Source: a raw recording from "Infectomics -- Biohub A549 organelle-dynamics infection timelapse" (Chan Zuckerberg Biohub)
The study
Live A549 human lung adenocarcinoma cells carrying fluorescent reporters are filmed in 3D on Mantis, a combined label-free and light-sheet microscope. With this marker the archive holds 30 fields labelled dengue virus, MOI 5, and 6 uninfected fields (well C2). Row C wells look unlike row D whatever their label, and the infected label of well D2 is doubtful, so comparisons between wells need care.

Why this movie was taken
It is one field of well D4 (dengue, MOI 5) in a collection on organelle dynamics during infection; it was not chosen for what it shows and may be uneventful. Left: fluorescence, green = SEC61B (endoplasmic reticulum), magenta = pAL40 (viral infection reporter). From general knowledge, not the record, such sensors are anchored in the endoplasmic reticulum and enter the nucleus once the viral protease cuts them. Right: label-free phase, same field, one plane. 67 frames, 30 min apart, 3 to 36 h after infection (taking the archive's time as the first frame); 0.227 µm per pixel. Fluorescence is a projection that may miss part of the cell depth, at gamma 0.7 and fixed contrast; bright parts can saturate. Bleaching, drift and focus are uncorrected.

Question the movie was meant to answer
How do the endoplasmic reticulum, the reporter signal and the cells' appearance behave over time in a field labelled dengue-infected?

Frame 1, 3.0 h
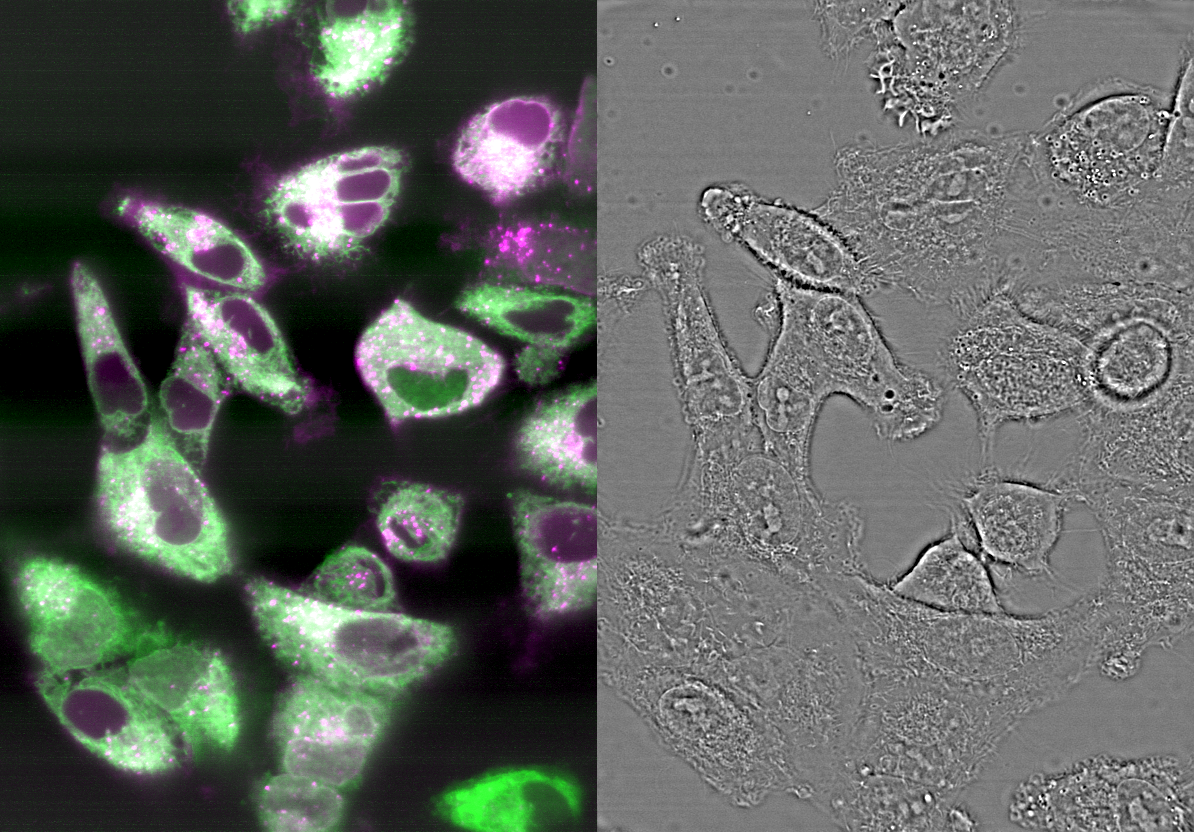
These A549 lung epithelial cells carry SEC61B, a subunit of the translocon through which new proteins enter the endoplasmic reticulum (ER), so it marks the ER and the nuclear envelope continuous with it. Dengue virus, an RNA virus, is known to translate its polyprotein at this membrane and remodel it into replication sites. If pAL40 works like other such sensors, the viral protease would cut it from the ER and its signal would build up in the nucleus. The experiment asks whether, when and in which cells that happens.

At 3 h most cells look intact and spread, with ER filling the cytoplasm, loosening into a network at thin edges and outlining the nuclei. The reporter largely overlaps the ER and also forms puncta, perhaps endolysosomes or aggregates. Many nuclei already hold a dim, even reporter signal, weaker than the cytoplasm. This early, it is more likely baseline leak or out-of-focus light than protease activity, so only a later rise within a given cell would be informative. Expression varies widely between cells. One cell has several nuclear compartments divided by ER-lined partitions, and two small, adjoining cells with narrow ER-free bars, probably condensed chromatin, may be finishing division.

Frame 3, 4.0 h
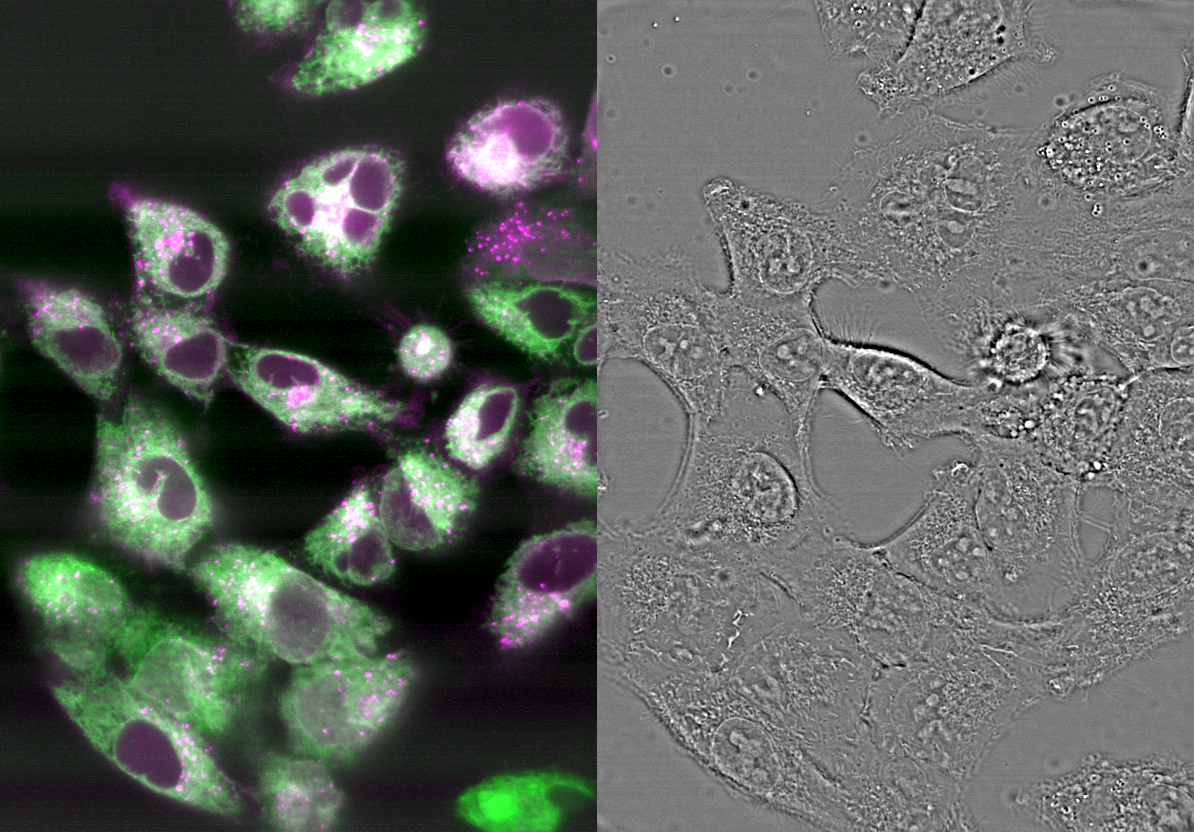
The two small cells complete mitotic exit, which supports the earlier guess. Their narrow ER-free bars become rounded nuclei enclosed by SEC61B-marked membrane by 3.5 h, and both daughters spread by 4 h. ER membrane is known to rebuild the envelope around decondensing chromatin.

A nearby cell, bright in both markers and with unusual diffuse SEC61B signal in its nucleus at 3 h, rounds by 3.5 h, leaving retraction fibres, then shrinks by 4 h. Its ER network collapses into a compact mass with bright inclusions, and its outline in phase becomes rough. The shrinkage favours death over mitotic rounding, though this is not yet certain. Dengue seems an unlikely cause this early; prior damage or stress is more plausible.

In the surviving cells, ER still fills the cytoplasm and nuclear reporter shows no clear rise, so there is no sign of protease activity yet. Several nuclei change shape around ER-lined folds, and the multi-compartment nucleus rearranges without separating.

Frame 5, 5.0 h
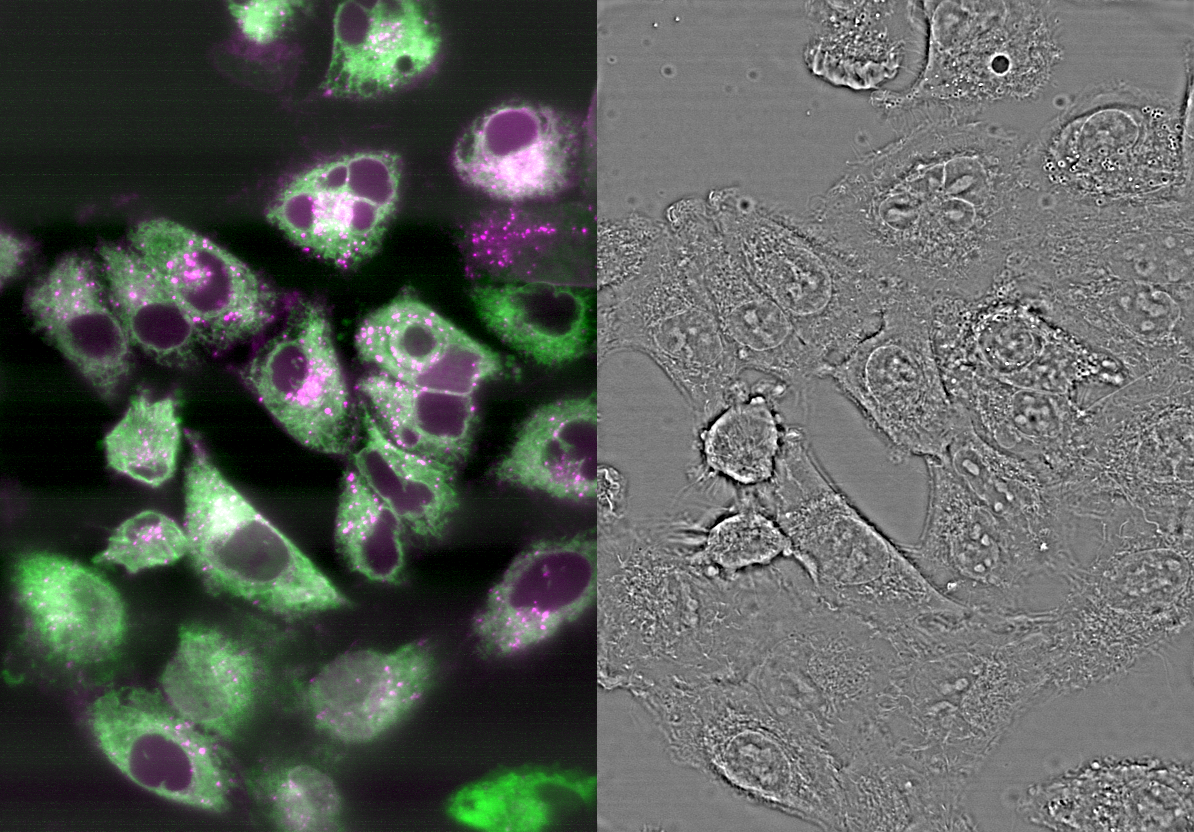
A large cell with a folded nucleus divides. Its reporter-filled nucleus is gone by 4.5 h, replaced by a jagged ER-free area crossed by SEC61B-marked membrane, probably chromosomes after envelope breakdown. By 5 h two small, phase-rough cells, with dark ER-free zones, stand apart in its place and are presumably its daughters. The jagged area lacks the dim reporter signal that filled the nucleus, as expected if a soluble nuclear pool dispersed into the cytosol. This suggests that at least some baseline nuclear signal is real rather than out-of-focus light.

The rounded cell judged likely to be dying re-spreads instead, correcting my earlier reading. It flattens by 4.5 h, and by 5 h its ER fills a broad cytoplasm and outlines a small round nuclear compartment, with a larger one alongside. Its rounding was reversible, perhaps temporary detachment or an abnormal mitosis.

Other nuclei show no clear reporter rise, so there is still no evidence of protease activity.

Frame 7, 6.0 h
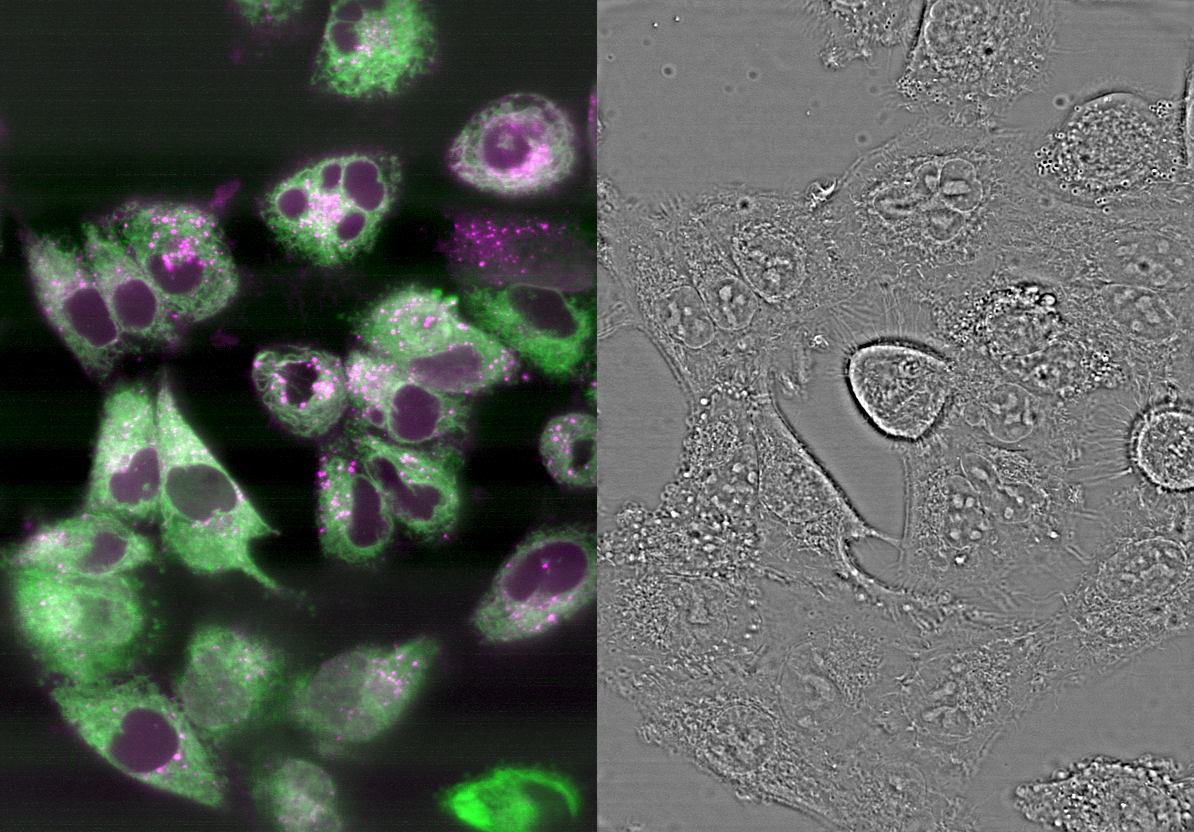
The cells keep cycling. The two daughters finish mitotic exit: by 5.5 h both have spread, and SEC61B-marked envelopes enclose nuclei that again hold a dim reporter signal, confirming the division. The signal's return within about 30 min suggests that some reporter is imported, or trapped as the envelope closes, without needing a new burst of viral protease.

Two more cells then round between 5.5 and 6 h, one beside the bright granular cell and one at the edge of the field. Retraction fibres keep each anchored, and a darker, irregular ER-free area replaces each reporter-filled nucleus. In the first, SEC61B-marked membrane forms curved strands around that area and reporter puncta surround it. This is probably early mitosis: the envelope breaks down, the soluble nuclear pool disperses and membranes stay mostly outside the chromosome and spindle region.

The granular cell remains attached, but ER now hides its small nuclear compartment. The remaining nuclei show no sustained reporter rise, so infection is still not evident.

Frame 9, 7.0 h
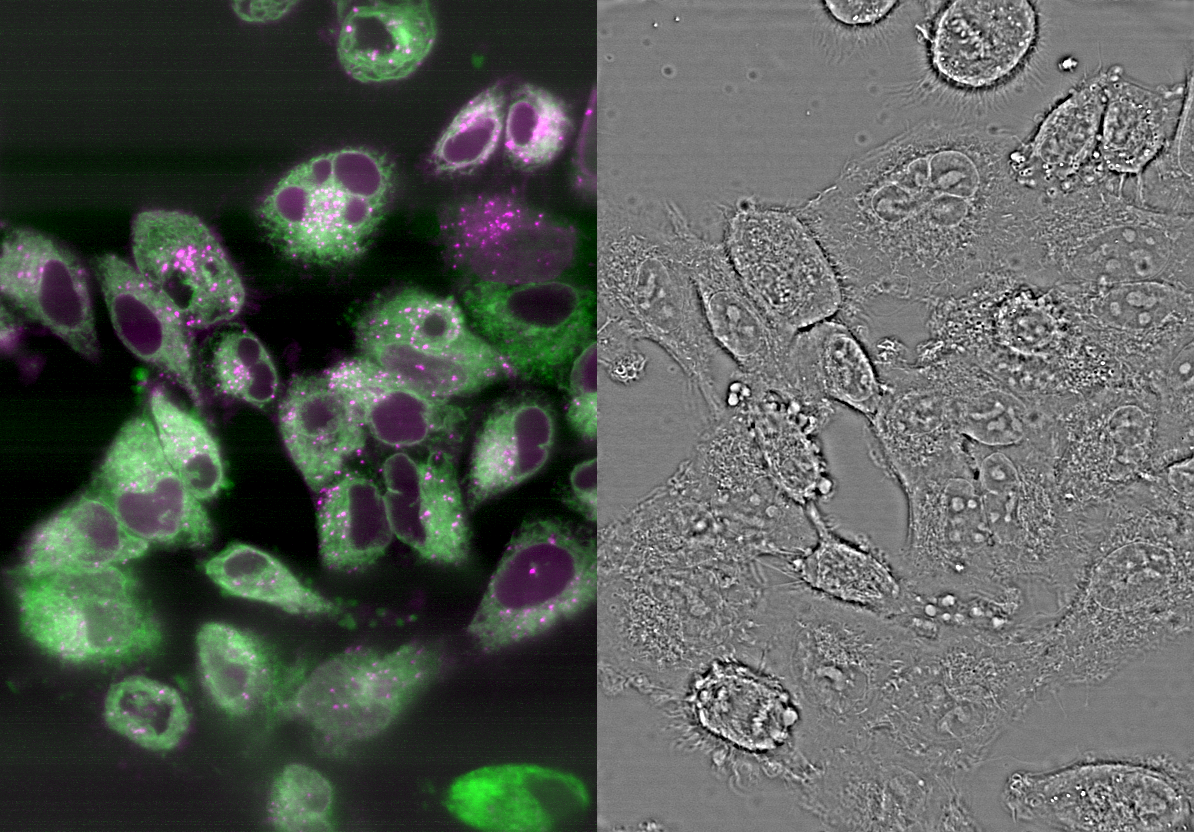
A wave of division passes through the field, so these cells are still getting through mitosis 7 h after virus was added. Both cells judged to be in early mitosis at 6 h have split by 6.5 h, and their daughters are spreading by 7 h. Two more, the pointed cell and the one with a ring-shaped nucleus, round up and lose their reporter-filled nuclei by 6.5 h, leaving ER-free spindle regions. By 7 h each has become two cells with ER-enclosed nuclei; a thin strand still joins the pointed cell's daughters, probably an intercellular bridge.

At 7 h a cell at the upper edge, one at the lower left and one beside the spreading daughters have jagged, reporter-poor clearings, so they have probably entered mitosis. This clustering may reflect partial synchrony after plating or medium change.

One new daughter has a two-part nucleus, perhaps from uneven envelope reassembly. Reporter returning to daughter nuclei fits post-mitotic recovery; non-dividing nuclei show no clear rise, so protease activity remains unsupported.

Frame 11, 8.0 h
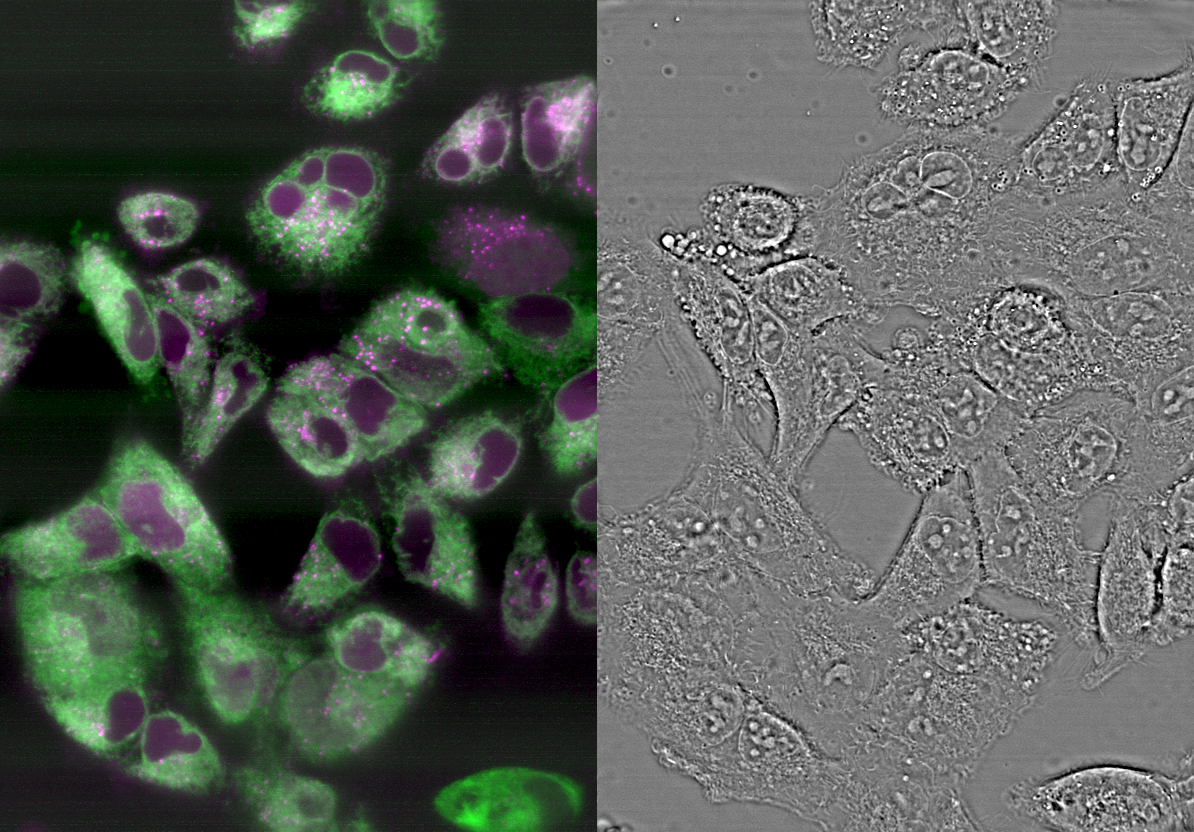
The division wave continues: all three cells suspected of entering mitosis at 7 h have split by 7.5 h, confirming those calls. By 8 h their daughters have SEC61B-outlined nuclei again holding dim reporter. One division, beside the earlier daughters, is rougher. One product is strongly blebbed at 7.5 h, but by 8 h the blebs have largely subsided and ER surrounds its small nucleus, so blebbing probably reflected cortical contraction during cytokinesis rather than death.

A large cell at the right edge, still with an intact reporter-filled nucleus at 7 h, shows a jagged ER-free area at 7.5 h and two narrow daughters by 8 h. Their ER-free areas remain small and uneven, suggesting nuclei are still reforming.

The pointed cell's daughters pull apart, stretching their bridge into a long SEC61B-containing thread that is no longer visible by 8 h. They have probably completed abscission, leaving ER continuity until late.

Reporter shows no clear nuclear rise beyond mitotic recovery, so protease activity remains unsupported.

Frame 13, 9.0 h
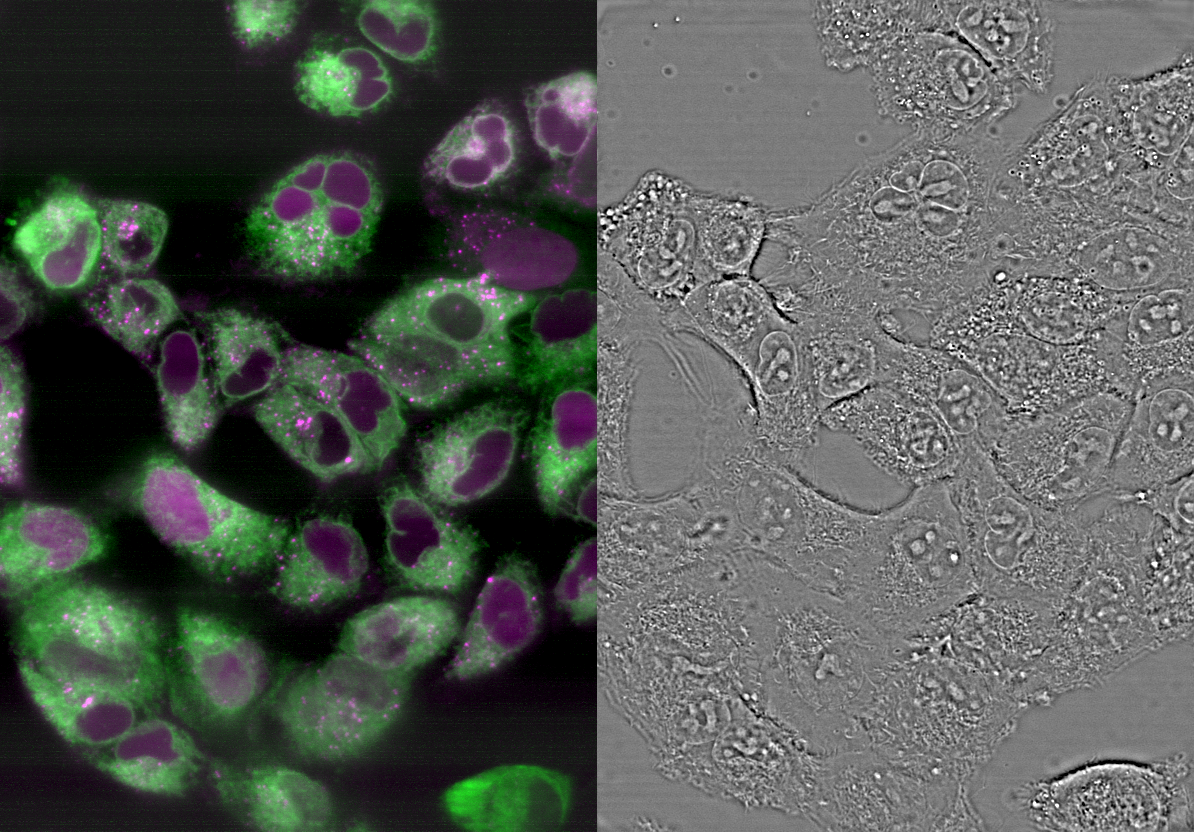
The division wave pauses: no new cell clearly enters mitosis, and recent daughters rebuild interphase organisation. The right-edge pair widens, and the daughter fully in view goes from a small, uneven clearing at 8 h to a large oval nucleus holding reporter at 9 h. The once-blebbing daughter's nucleus also expands and the cell flattens, supporting survival, though its nuclear reporter stays low. Nuclear growth is probably driven by import and chromatin decondensation, with ER supplying envelope membrane. In several daughters, reporter puncta cluster beside the nucleus, possibly endolysosomes regathering near the centrosome.

The elongated, SEC61B-bright cell shortens into a compact, blebbing shape but keeps an outlined nucleus; this looks like contraction, not clear death.

Two neighbouring cells move apart while their nuclear reporter rises about 1.7-fold between 8 and 9 h and nearby nuclei stay dim. They are sisters, born in the division at 5 h, and they brighten together, so they may have inherited the same infection or the same reporter level from their mother. In the brighter sister the nucleus also gains reporter relative to SEC61B, so thickness alone is unlikely. This is the first candidate for protease release, but it must persist and grow to count.

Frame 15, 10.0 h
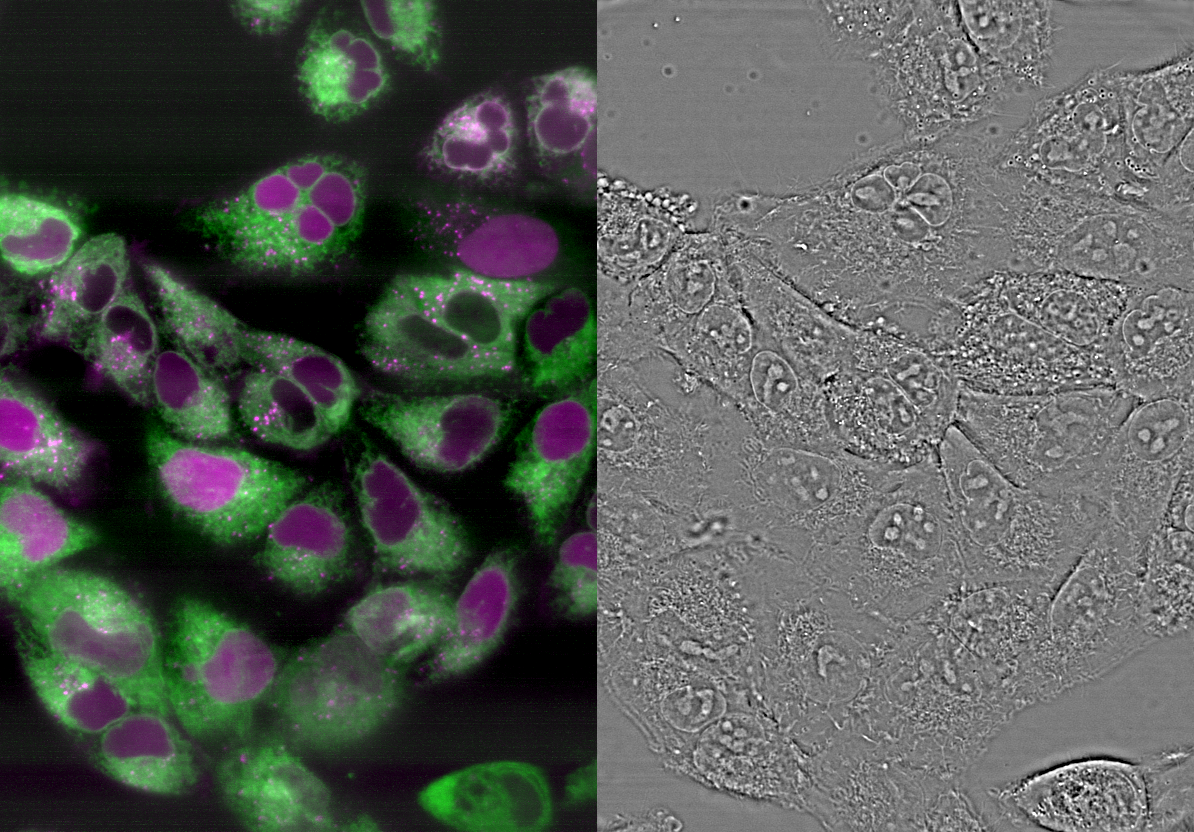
The nuclear reporter signal now rises in several cells at once, the best evidence so far for release from the ER. The two sisters born at 5 h keep brightening from 9 to 10 h, meeting the test of persistence, and in both the nucleus gains reporter relative to SEC61B. The four-compartment nucleus, the large ER-poor cell near the upper right and cells at both side edges brighten too. Other nuclei, including those of several recent daughters, stay dim, which argues against a field-wide intensity change. Viral protease could be cutting the anchor in some cells, and the timing fits: in other cells with an ER-anchored dengue sensor, nuclear signal began to rise about 8 h after infection and did not rise in uninfected cells (PMC9640912). Cell flattening or a rising baseline leak could still contribute. Puncta remain, so any release is incomplete.

The cells also spread and migrate into the two cell-free gaps, which narrow by 9.5 h and are largely closed by 10 h. The SEC61B-bright contracted cell spreads, then blebs again at the left edge with its nucleus still outlined, so it remains alive. No new division is clear. Cells still look healthy, with ordinary ER networks and no obvious cytopathic effect.

